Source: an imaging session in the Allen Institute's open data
# A chorus, specialists and gap cells: three response patterns among the somatostatin neurons of one mouse

Somatostatin (Sst) interneurons are usually described as poolers. They gather excitation from many neighbouring pyramidal cells and return it as inhibition onto dendrites, so their activity should be a broad summary of how hard the cortex is being driven. In this mouse about half of the recorded Sst cells behaved that way. They liked the same pictures, fluctuated together across two visual areas and surged during a film.

Most of the others did something quite different. Eight responded to between one and three of the pictures the mouse had been trained on, almost without fail, and all but one nearly ignored the film. Another eight were active in the grey gaps between pictures, at a level that depended on which picture had just gone. These two minorities lay mostly in the two shallowest fields of view. I call the three groups the chorus, the specialists and the gap cells. The names describe behaviour in one session and are not established cell types.

## The circuit and the experiment

Other work supplies the wiring. Excitatory synapses onto Sst cells strengthen during a burst of input, so Sst inhibition arrives with a delay (Stachniak and colleagues, 2023). Sst cells and a second class of interneuron, the VIP cells, inhibit each other, with Sst cells favouring strong stimuli and VIP cells weak ones (Millman and colleagues, 2020). Experience matters too: Sst cells in layer 4 respond more to a familiar grating than to a new one (Hayden and colleagues, 2021).

Here, calcium signals were imaged about 11 times a second from 42 Sst cells in an adult male mouse. Thirty-four lay in primary visual cortex (V1), at nominal depths of 75, 150, 230 and 300 µm. Eight lay in the neighbouring lateromedial area (LM), at about 230 and 290 µm.

For an hour, a natural picture flashed for a quarter of a second every three quarters of a second. The mouse, free to run on a wheel, earned water by licking when the picture changed. It had met the eight pictures, here called A to H, in 45 earlier sessions. There were 285 changes, five of them rewarded automatically, and 173 flashes were omitted. Five minutes of grey screen came before and after the task, and the session ended with ten showings of a 30-second film.

Thirty-eight cells distinguished among the pictures. Thirty of them were driven by the flash, reaching half their peak about 0.15 seconds after it began, and eight were most active between flashes. Three of the remaining four came alive only at one moment of the film.

## Some Sst cells respond to a single picture

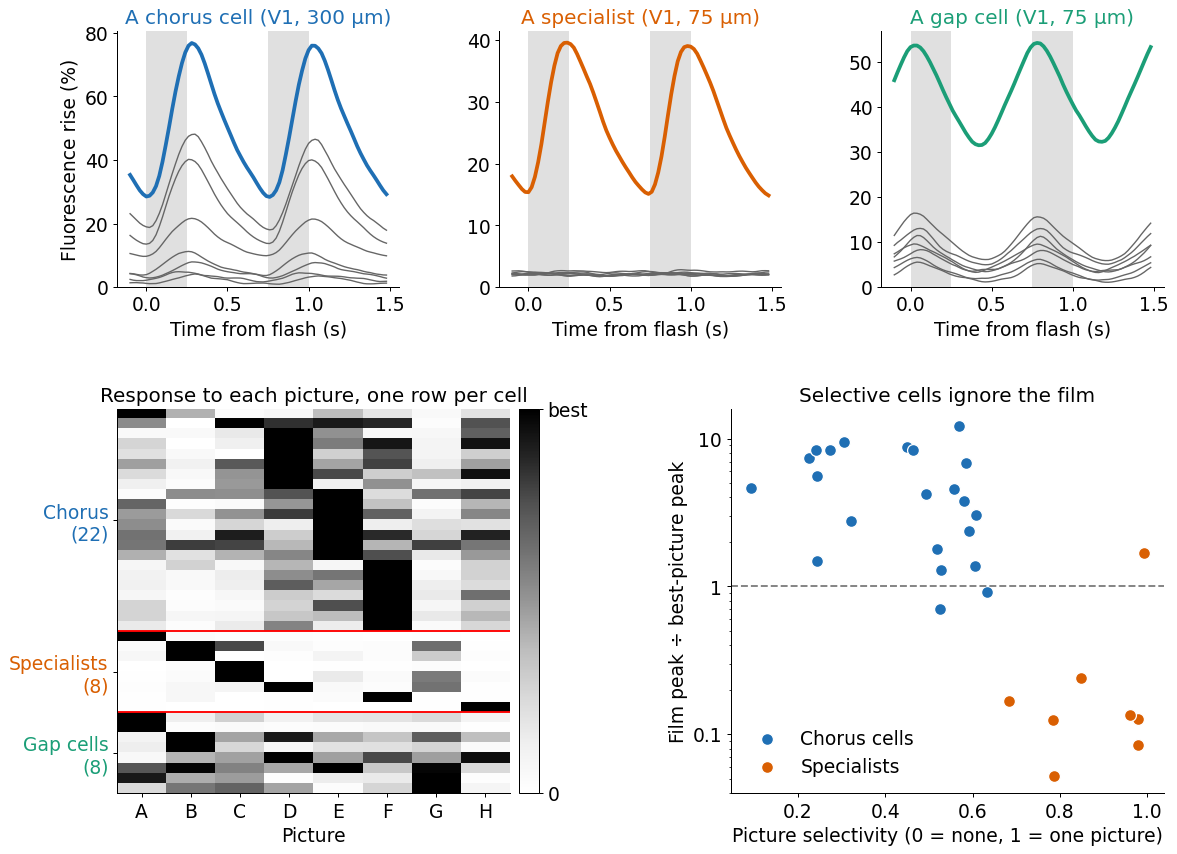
*Top: one cell of each kind, with its best picture in colour and the other seven in grey. Shading marks flashes. Bottom: every responsive cell's preferences, and the link between selectivity and the response to the film.*

The eight specialists are the flash-driven cells that scored above 0.65 on a selectivity scale running from 0 (all pictures equal) to 1 (one picture only). Four responded to just one picture, their second best yielding 6% of the response or less. They were also dependable. Each specialist gave a detectable response on 91 to 100% of repeated flashes of its best picture.

Between them they had six different favourites. These eight cells were enough to identify the picture on 92% of held-out flashes, where chance is 12.5%. Eight chorus cells typically managed 69%, and it took all 22 to reach 93%, a difference that partly follows from how the groups were defined.

Selectivity varied continuously, and the dividing line between specialists and chorus is my choice. But the film, which was not part of the rule, separated them almost cleanly. In seven of the eight specialists the film's best moment produced less than a quarter of the response to the best picture. In 20 of the 22 chorus cells the film beat every picture. The exception among the specialists was the only one in LM, which responded strongly to a single scene.

A cell that summed its neighbours indiscriminately could hardly be this selective. Specialists may receive strong input from a few similarly tuned excitatory cells, or have a high threshold that only one input pattern crosses. The calcium indicator, which under-reports weak firing, may sharpen the effect. It is tempting to guess that weeks of training tuned these cells to the task pictures. But a short film may simply lack the feature a specialist needs, just as the pictures failed to drive the three cells that answered one moment of the film.

## A chorus spans V1 and LM

The 22 chorus cells typically responded to five pictures at a quarter or more of their best response. They largely agreed on which were good: 20 preferred D, E or F. Only two of the eight specialists preferred one of those three, so the specialists mostly covered pictures that the chorus neglected.

Chorus cells also shared their good and bad moments. Across repeats of the same picture, the responses of two chorus cells had an average correlation of 0.13, and 98% of pairs were positive. Between a chorus cell and a specialist the figure was 0.01. Running, pupil size, eye position, licking, brain movement and slow drift accounted for about a quarter of the sharing, leaving 0.10. With those removed, the pooled V1 chorus and the pooled LM chorus still rose and fell together with a correlation of 0.39. Specialists remained only weakly tied to the chorus, at 0.04, even while their own picture was showing.

The groups were unevenly spread in depth. Twelve of the 16 specialists and gap cells lay at 75 or 150 µm, against three of the 22 chorus cells. Each depth in V1 was a single field of view, and the shallowest held more cell bodies than expected so near the surface, so this is a hint of layering and no more.

The chorus is what pooling predicts. Cells that sample large, overlapping sets of pyramidal neurons inherit the average preference and the common fluctuations of those neurons. The connections between V1 and LM could then keep the two pools in step.

## The film sets the chorus against the gap cells

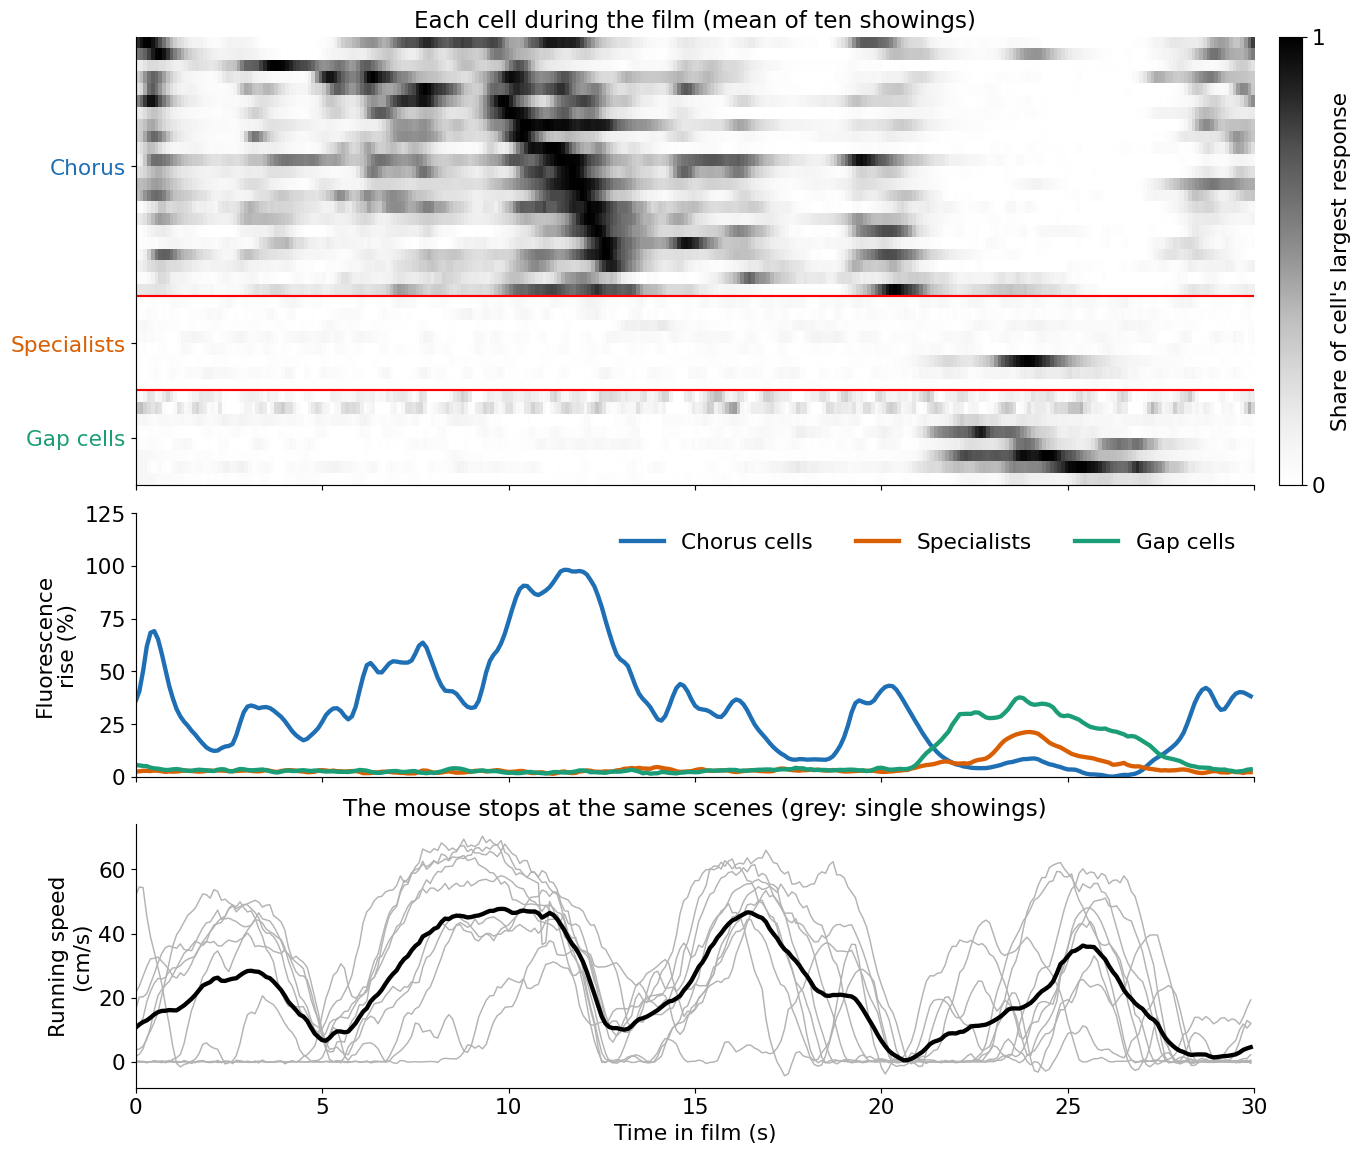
*Average responses to the film, cell by cell and group by group, with the mouse's running below. One cell supplies about half of the gap cells' average, and another nearly all of the specialists' peak.*

The film drove the typical chorus cell to 4.4 times its peak for the best picture. Part of that reflects calcium accumulating under continuous stimulation. Allowing for this, and comparing only with the end of the task, the advantage was still 2.2-fold. Fifteen of the 22 cells peaked within the same three seconds, about 10 to 13 seconds into the clip.

From about 22 to 27 seconds the chorus fell nearly silent. Its fluorescence averaged 4% above baseline, about its level on a grey screen, compared with 41% over the first 21 seconds. In that lull the gap cells switched on. All six that responded to the film peaked there, and as a group they were more active in the lull on all ten showings. The lone film-responsive specialist fired there too.

Unexpectedly, the film also steered the mouse. With no reward on offer, it ran and stopped at the same scenes, and at 20.6 seconds it was nearly stationary on every showing. Its speed profiles correlated at 0.41 between showings, against at most 0.15 for equivalent stretches earlier in the session. Any apparent film response could therefore be a running response. Running did roughly double chorus activity during the effective scenes, from 25% to 48% above baseline. But it did not create the lull, in which the chorus stayed at 4% whether the mouse ran or stood still.

The still pictures set the two groups against each other too. Gap cells were most active after the pictures that drove the chorus least. Across the eight pictures the two groups' average preferences correlated at −0.84, and seven of the eight gap cells leaned that way.

The simplest reading is that gap cells are suppressed whenever the cortex is strongly driven and are released when the drive fades. Whether the chorus itself does the suppressing is unclear. Across repeats of one picture, a stronger chorus response was not followed by weaker gap activity; the correlation was essentially zero.

## Responses in LM build as a picture repeats

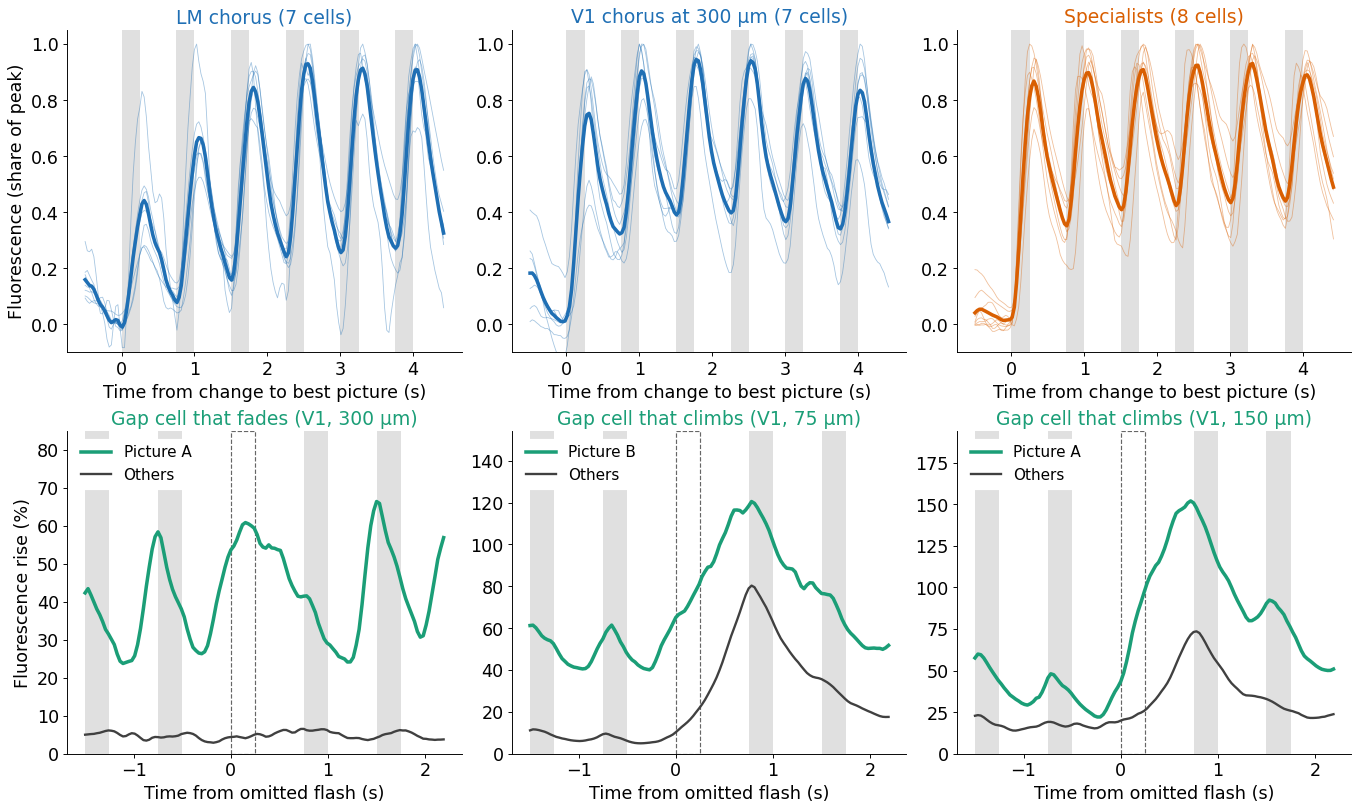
*Top: the first six flashes of each cell's best picture, with single cells as thin lines. Later peaks ride on fluorescence left from earlier ones, which the percentages in the text subtract. Bottom: three gap cells around an omitted flash, marked by the dashed box.*

Visual responses commonly shrink with repetition. In the LM chorus they first grew. The opening flash of a cell's best picture evoked about half the response of the fourth and fifth flashes, and six of the seven cells fell between 35 and 56%. The build-up took about two seconds. It was still there after the mouse stopped working, so licking and reward do not explain it. The indicator might explain much of it, because it can respond more strongly when calcium is already raised. At equal levels of leftover calcium, the first response was anywhere from 60 to about 100% of the later ones, depending on how flashes were compared.

Other cells carried as much leftover calcium yet behaved differently. V1 chorus cells at 300 µm typically started at full strength (105%), and so did the specialists (116%). Shallower V1 chorus cells were intermediate, at 69%. Averaged over all pictures, a change raised the deep V1 response by 38% over the preceding flash, left the shallower V1 response about the same and lowered the LM response by 12%. The effect of a change thus varied with depth as well as area. The build-up did not continue indefinitely, and beyond the fifteenth repeat chorus responses had sagged by about a fifth.

An omission also split the groups. The next flash evoked 24% less than usual in the chorus and 18% more in the specialists. This chorus deficit may also owe something to the indicator, because it vanished when flashes were matched for leftover calcium.

Both growing and fading Sst responses are known in V1 (Heintz and colleagues, 2022). Strengthening synapses could produce the growth, although the effect would have to survive half a second of grey. Growing input from the surrounding network is an alternative. If the growth does reflect firing, LM dendrites may get a second or two of lighter inhibition when an effective picture first appears.

## Gap cells carry a trace of the last picture

The eight gap cells, all in V1, became active about a quarter of a second after the picture disappeared. Their activity peaked 0.3 to 0.5 seconds into the grey interval and fell when the next picture arrived.

Their activity depended on what had just been shown. Three responded at least three times more after one picture than after any other. Fresh calcium events in the gap identified the preceding picture 30% of the time, against at most 14% with shuffled timing. The trace was not theirs alone, since the specialists' lingering activity managed 25%. When a flash was omitted, the gap cells' trace faded to 18% by the end of the lengthened gap.

Omissions revealed two behaviours. Four gap cells kept climbing until the next picture, reaching 1.6 to 4.7 times their level in an ordinary gap. The other four levelled off or faded. Only one of the 30 flash-driven cells, a deep V1 chorus cell, clearly climbed, and only to 1.3 times its usual level.

Climbing through gaps and omissions is the known signature of VIP cells viewing familiar pictures (Garrett and colleagues, 2020). It is surprising in Sst cells, which VIP cells are expected to suppress at exactly that time. It need not signal a violated expectation, however. The two strongest climbers were nearly twice as active on the plain grey screen before the task as during the task, and they also fired in the film's lull. Recovery from a suppression whose depth depends on the picture could explain much of this. That agrees with a report that such ramps occur in naive mice and reflect relaxation after a stimulus (Huang and colleagues, 2026).

## The cells kept reporting after the mouse quit

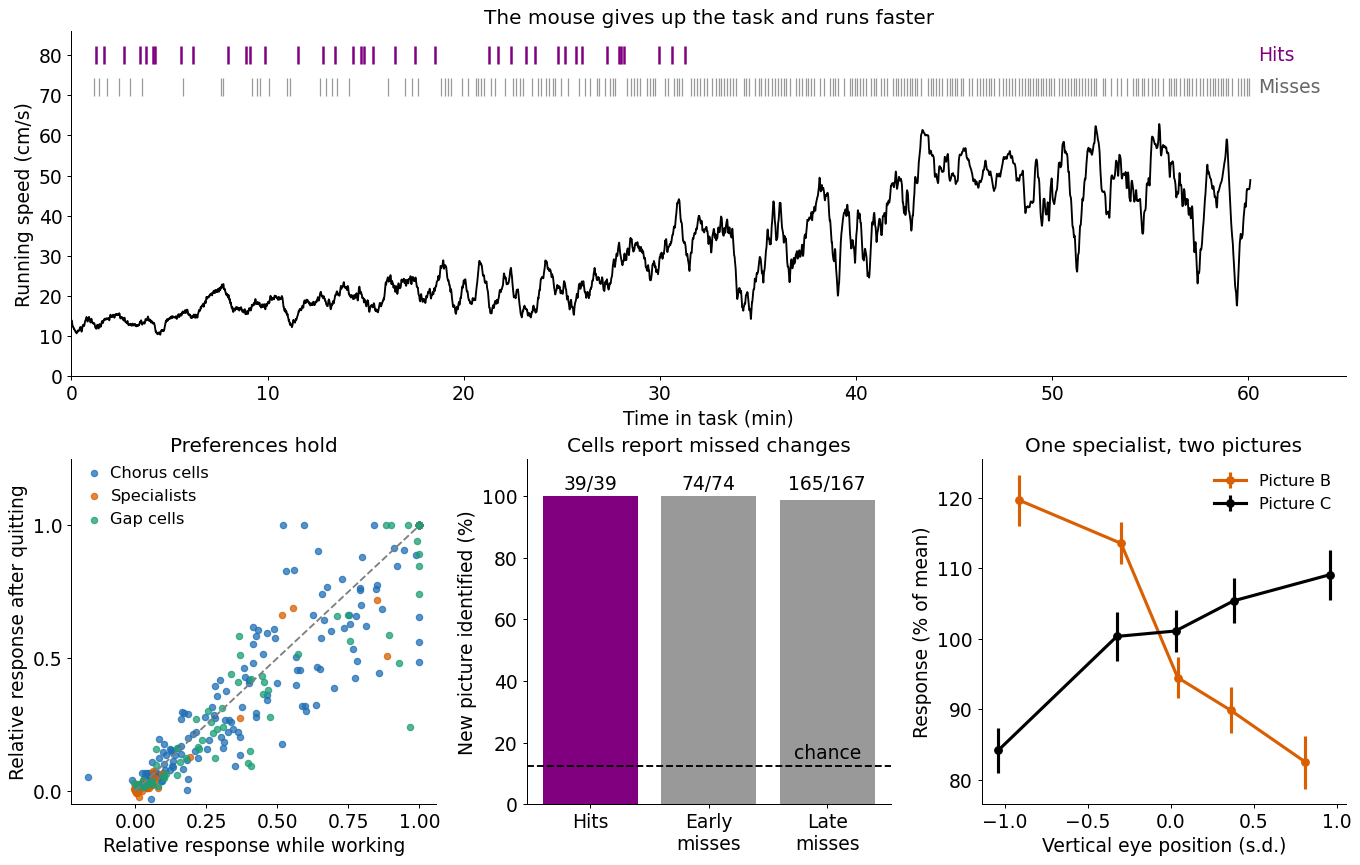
*Top: hits, misses and running through the hour. Bottom: preferences before and after the mouse quit (one dot per cell and picture), identification of the new picture at each change, and the effect of eye position on one specialist.*

The mouse performed modestly. In the first 31 minutes it caught 39 of 113 changes, and licked on 2 of 15 sham changes. It then caught none of the remaining 167. It was far from drowsy: its average speed rose from 20 to 43 cm/s and its pupil widened by 11%.

The cells' preferences barely moved. Their response profiles before and after quitting had a median correlation of 0.97. Thirty-two of the 38 cells kept the same best picture, including every specialist. A readout learned in the first half identified 99% of repeated flashes in the second. Response sizes were less steady, with the typical chorus cell gaining 30%. Those gains tracked slow changes in each cell's resting brightness, so they may reflect drifting focus as much as a change of state.

The population identified the new picture on all 39 hits and on 239 of 241 misses. In no group did the size of the response, or activity on the flash before, distinguish hits from misses. The wheel gave better warning of action than the neurons did. The mouse began braking about half a second before a lick, slowing from 21 to 7 cm/s by the start of 197 bouts that no change had prompted. In the last three quarters of a second before those licks, all three groups stayed at the level expected from the stimulus. They dipped slightly afterwards, as the mouse came to a stop.

Misses therefore did not arise because the picture failed to reach this part of the circuit. The failure probably lay in comparing it with the previous picture, or in the motivation to respond.

## Running boosts most cells, and gaze shifts the specialists

When the mouse paused during the second half, chorus responses fell to a median 73% of their running size, and 21 of the 22 cells declined. Six of the eight specialists and six of the eight gap cells declined too, the specialists typically by less. This matches earlier findings that running boosts Sst responses to large stimuli (Dipoppa and colleagues, 2018). The pictures themselves influenced running: after quitting, the mouse averaged 61 cm/s during picture B and 40 cm/s during the others. Even so, preferences were essentially unchanged at matched speeds. Moment-to-moment pupil size mattered little, with a median correlation of 0.06 with response size.

Where the eye pointed mattered more for the specialists. In five of the eight, the response to the best picture followed small vertical shifts of the eye, with correlations of 0.43 to 0.63 in magnitude after allowing for running, pupil and brain movement. The direction held in both halves of the session. Only three of the 22 chorus cells exceeded 0.4. In one specialist, the same shift weakened the response to picture B and strengthened the response to picture C, which neither arousal nor a change of focus would easily do. This suggests that specialists respond to a local feature that slides in and out of a small receptive field.

Quick sideways eye movements were followed by larger responses. On the next flash, chorus cells responded 0.34 standard deviations above expectation. For pictures that drove each cell, and allowing for running, pupil and gaze, the boost was similar in the chorus and the specialists (0.28 and 0.22). These movements tended to come as the mouse resumed running, so the cause could be a refreshed retinal image or a burst of arousal.

## What this suggests

In this mouse, the average Sst response concealed three signals: a shared measure of visual drive, a precise report of particular pictures, and activity that filled the pauses. If the cells inhibit their targets as Sst cells generally do, dendrites receive both blanket and picture-specific inhibition, and some remain inhibited between stimuli.

The cells' identity is the main uncertainty, since it rests on the genetic label alone. This mouse line also labels some fast-spiking interneurons, about 6 to 10% of labelled cells in most layers and 3% in upper V1 (Hu and colleagues, 2013). That is too few to account for 16 of 42 cells, unless imaging strongly favoured them. But only active cells are detected, and the groups here are small. Whether they correspond to molecular subtypes, and whether training made the specialists, cannot be decided from one session.

